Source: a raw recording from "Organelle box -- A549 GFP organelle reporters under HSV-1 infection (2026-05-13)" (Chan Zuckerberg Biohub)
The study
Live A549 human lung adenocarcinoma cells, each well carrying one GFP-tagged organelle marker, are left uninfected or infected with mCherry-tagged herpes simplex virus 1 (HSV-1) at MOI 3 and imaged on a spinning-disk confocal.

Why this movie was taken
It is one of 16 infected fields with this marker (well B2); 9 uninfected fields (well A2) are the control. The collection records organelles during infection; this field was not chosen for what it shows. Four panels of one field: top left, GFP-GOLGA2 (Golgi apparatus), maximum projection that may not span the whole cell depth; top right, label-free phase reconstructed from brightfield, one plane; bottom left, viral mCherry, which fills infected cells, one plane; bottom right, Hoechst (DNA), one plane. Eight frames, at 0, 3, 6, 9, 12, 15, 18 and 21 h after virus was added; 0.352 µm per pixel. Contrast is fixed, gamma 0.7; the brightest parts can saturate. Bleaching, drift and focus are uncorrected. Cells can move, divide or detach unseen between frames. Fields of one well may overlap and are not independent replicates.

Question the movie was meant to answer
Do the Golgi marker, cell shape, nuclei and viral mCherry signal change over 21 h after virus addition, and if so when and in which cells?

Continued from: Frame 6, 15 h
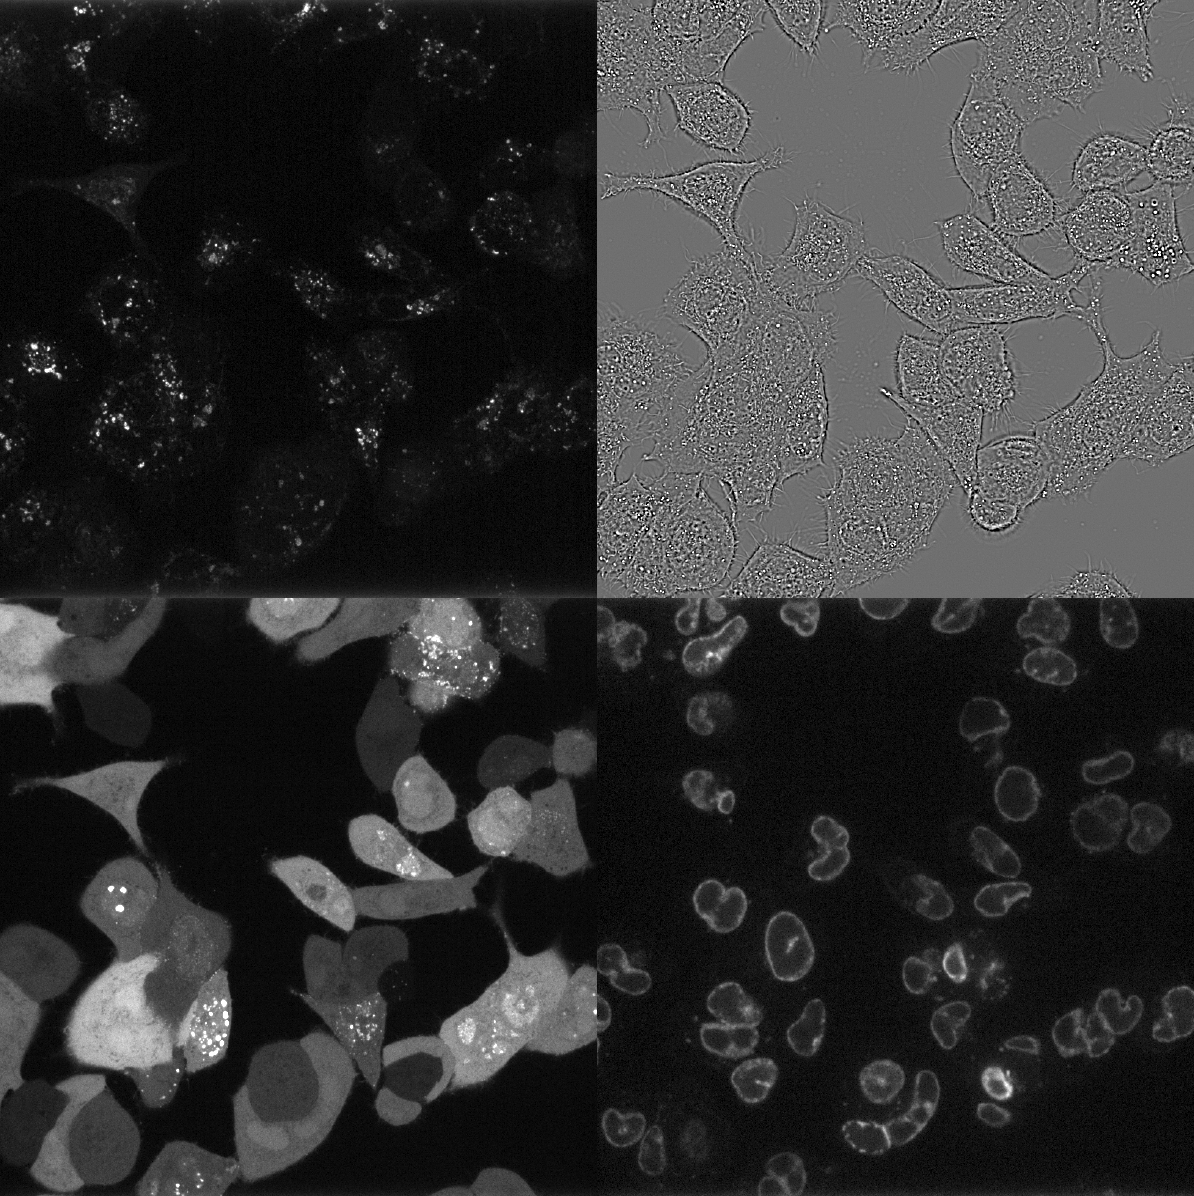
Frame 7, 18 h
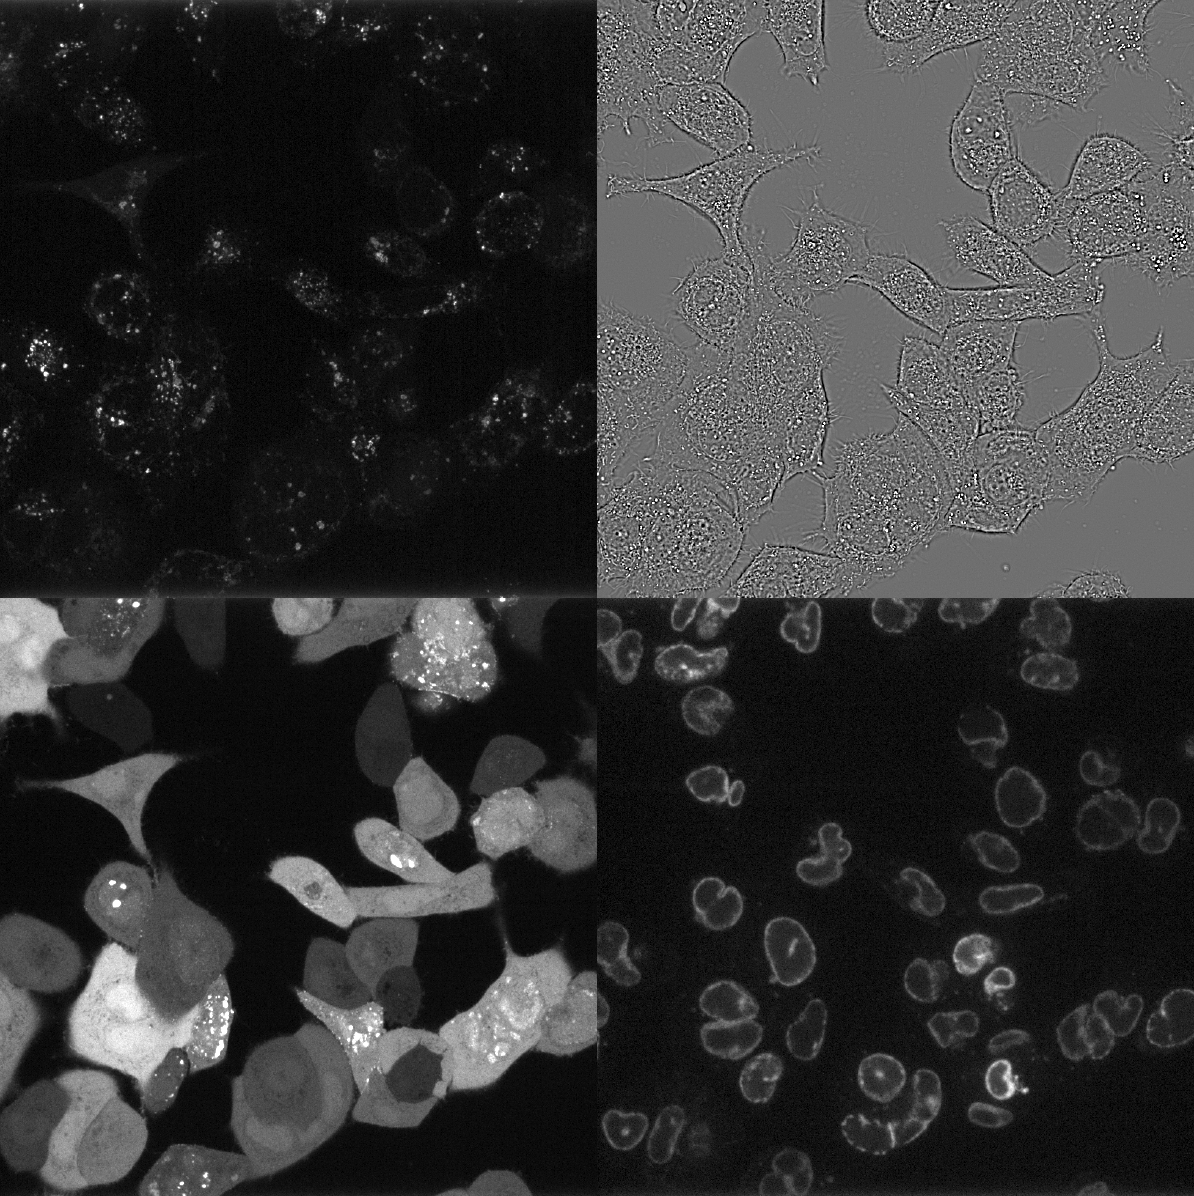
Late infection is still progressing, but the sheet has not collapsed. Most of the central cluster is respreading: where Hoechst fragments lay, a small cell now shows weak mCherry and a compact, rimmed nucleus, and the very bright nucleus beside it has become larger and more textured, so my suggestion of death looks premature for these two. The dim cell below them is different. Its nucleus is still very bright, now cup-shaped with small Hoechst-positive fragments beside it, and its mCherry stays weak, so it may be degenerating. The rounded lower pair has flattened, so adhesion can be regained despite viral expression.

The bar-shaped central cell now nearly matches its brighter spindle neighbour. That neighbour has not dimmed and a faint border remains, so delayed expression explains this more simply than fusion.

GOLGA2 remains as dispersed puncta, without a compact ribbon re-forming. Signal per nucleus is about 40% below its starting level, against roughly 15–25% in uninfected fields whose Golgi stays compact, so fading alone does not explain the dispersal. In the left-hand cell, three persistent mCherry spots lie inside the nuclear outline, so these are nuclear accumulations rather than lysosomes.

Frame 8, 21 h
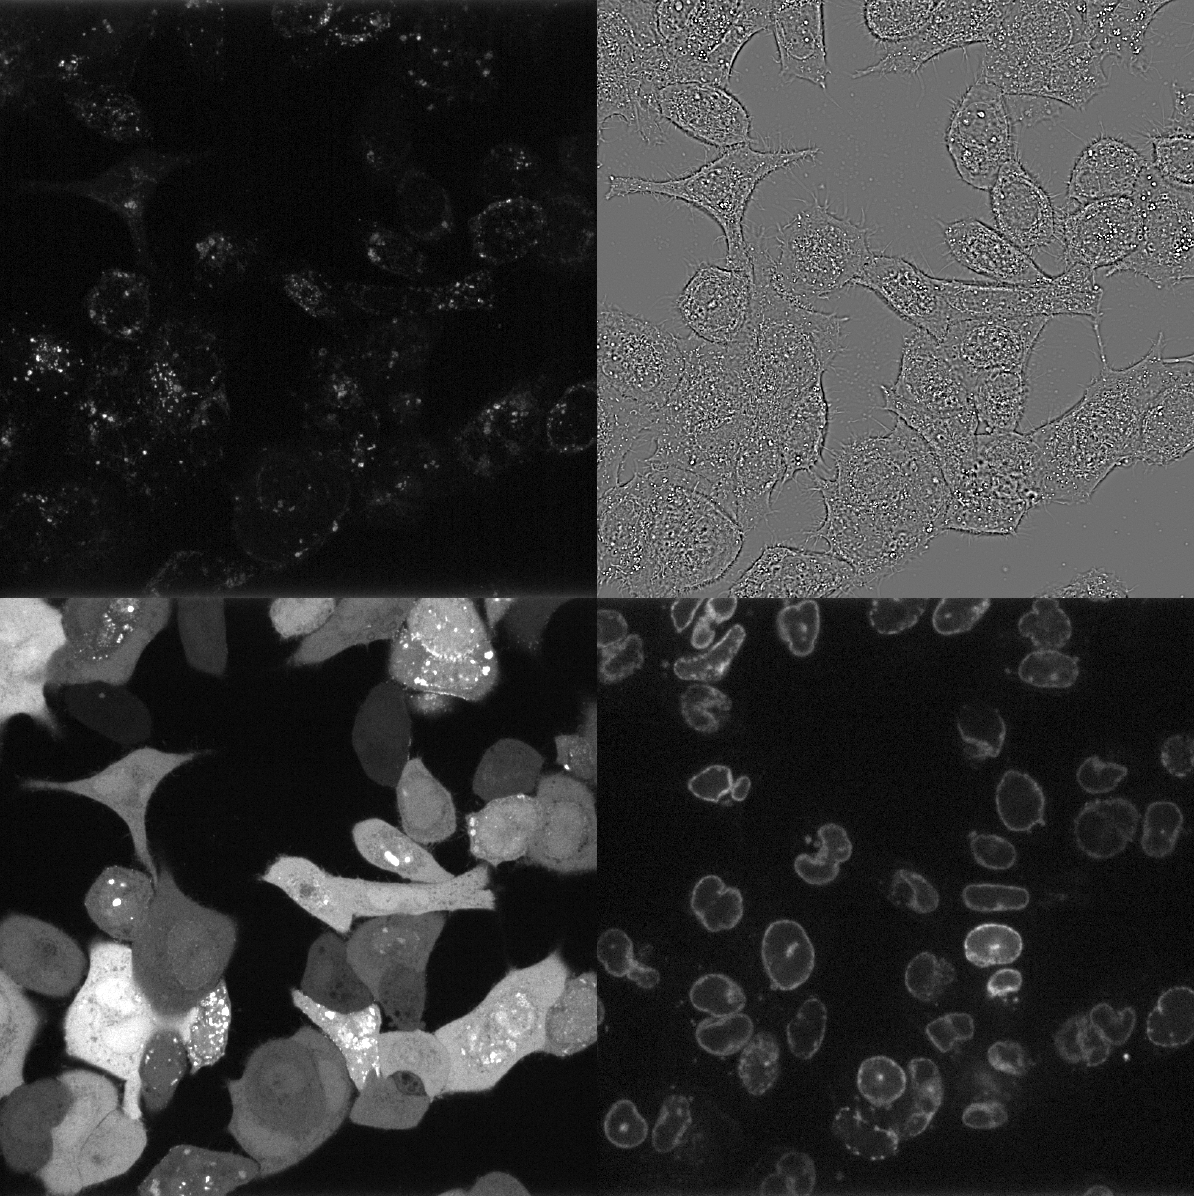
Most of the sheet stays attached while late infection keeps remodelling it; about as many nuclei are in view as at the start. Some neighbours may now be fusing. The bar-shaped cell and its spindle neighbour have near-uniform mCherry with no dip where the border was, so fusion is now more plausible than I judged at 18 h, though overlap could hide a boundary. At lower left, a rounded cell has risen to match its brighter neighbour but keeps a thin seam, and the cell on that neighbour's other side is still sharply dimmer.

The central cluster continues to respread: its very bright nucleus has enlarged into a smooth oval with a Hoechst rim, further evidence against death. The dim cell below it has not clearly recovered. Its bright, cup-shaped nucleus has gone from the imaged plane, leaving a blur, and its dark mCherry area has shrunk to a small patch with hole-like spots. It may be dying, covered by neighbours or simply out of plane.

GOLGA2 stays dispersed; the left-edge cell's cluster had already spread by 18 h and changes little now. Across the movie, Golgi dispersal accompanied infection while early rounding partly reversed. Uninfected fields imaged alongside kept compact Golgi and even nuclei and closed their gaps, so these changes follow virus addition rather than imaging alone.

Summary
HSV-1 is known to send its genome to the nucleus, express genes in waves and later use host membranes for envelopment. Here A549 cells began as a spread sheet, most with a compact GOLGA2 patch beside the nucleus, and most kept that layout at 3 h, when two rounded cells showed at most a trace of mCherry. By 6 h many cells had rounded or tapered, several nuclei had Hoechst-bright rims, and mCherry was plain in about four cells and faint in about nine more, including most of those with rimmed nuclei. Plainly positive cells rose to more than twenty at 9 h and roughly thirty at 12 h, and nearly all were positive by 15 h, so expression began at different times in cells exposed together. Dark nuclear interiors probably mark growing replication compartments that displace chromatin, and mCherry often concentrates inside them. GOLGA2 ribbons loosened into clumps by 9 h and scattered puncta by 12–21 h, without re-forming. Many rounded cells respread, including some I had wrongly suspected of dying; the fate of one central cell is unresolved. Most of the sheet stayed attached, and some neighbours probably fused.

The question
Yes, all four features change, and uninfected fields do not change in the same way. Cell-free area rises from 11–12% at 0–3 h to 23% at 6 h and 32% at 12 h, then falls to 24%, whereas three uninfected fields steadily close their gaps. Strongly rimmed nuclei rise from almost none to about half by 15 h (at most about a tenth in uninfected fields). Large compact GOLGA2 patches fall from 26 to 19 at 6 h, 6 at 9 h and 3 at 12 h, while uninfected fields keep 20 or more. mCherry appears by 3–6 h in the earliest cells and in most by 12 h; Golgi dispersal begins in the earliest cells by 3–6 h. A second infected field of the same well repeats the pattern. The changes therefore follow virus addition, although different wells, non-independent fields, 3-hour intervals and single-plane nuclei limit single-cell ordering. GOLGA2 signal per nucleus falls about 45%, against nearly 30% in uninfected fields, so some fading is unrelated to virus and protein loss is not established.

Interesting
1. The spiky-edged cell right of the left-hand spindle cell develops a rimmed, lobed nucleus and GOLGA2 puncta by 9 h, yet shows no clear mCherry through 21 h. It may carry reporter-poor or stalled virus, or be responding to its surroundings. The observation is fairly secure, the cause unknown. ICP4 and ICP8 staining of the same cell would test this.

2. Cells round early, then respread while mCherry rises. Uninfected cells do not retract in this way, so imaging alone is an unlikely cause. Infected cells may rebuild adhesions: in other cells the viral pUL7–pUL51 complex localizes to focal adhesions and helps keep infected cells attached [PMC5215335]. Respreading is clear; the mechanism is a guess. UV-inactivated virus and an adhesion marker would test whether viral gene expression is needed.

3. Some neighbours come to share near-uniform mCherry: the tapered cell and the one beside it at the right, the two-nucleus crescent at the bottom, and the central bar and spindle pair. Other touching cells, including the outermost one at the right, keep sharp differences. Fusion may depend on glycoprotein levels or contact. I am moderately confident at the right and in the crescent, less so centrally. Membrane-labelled z-stacks, photobleaching across the contact and a gB-deficient virus would test it.

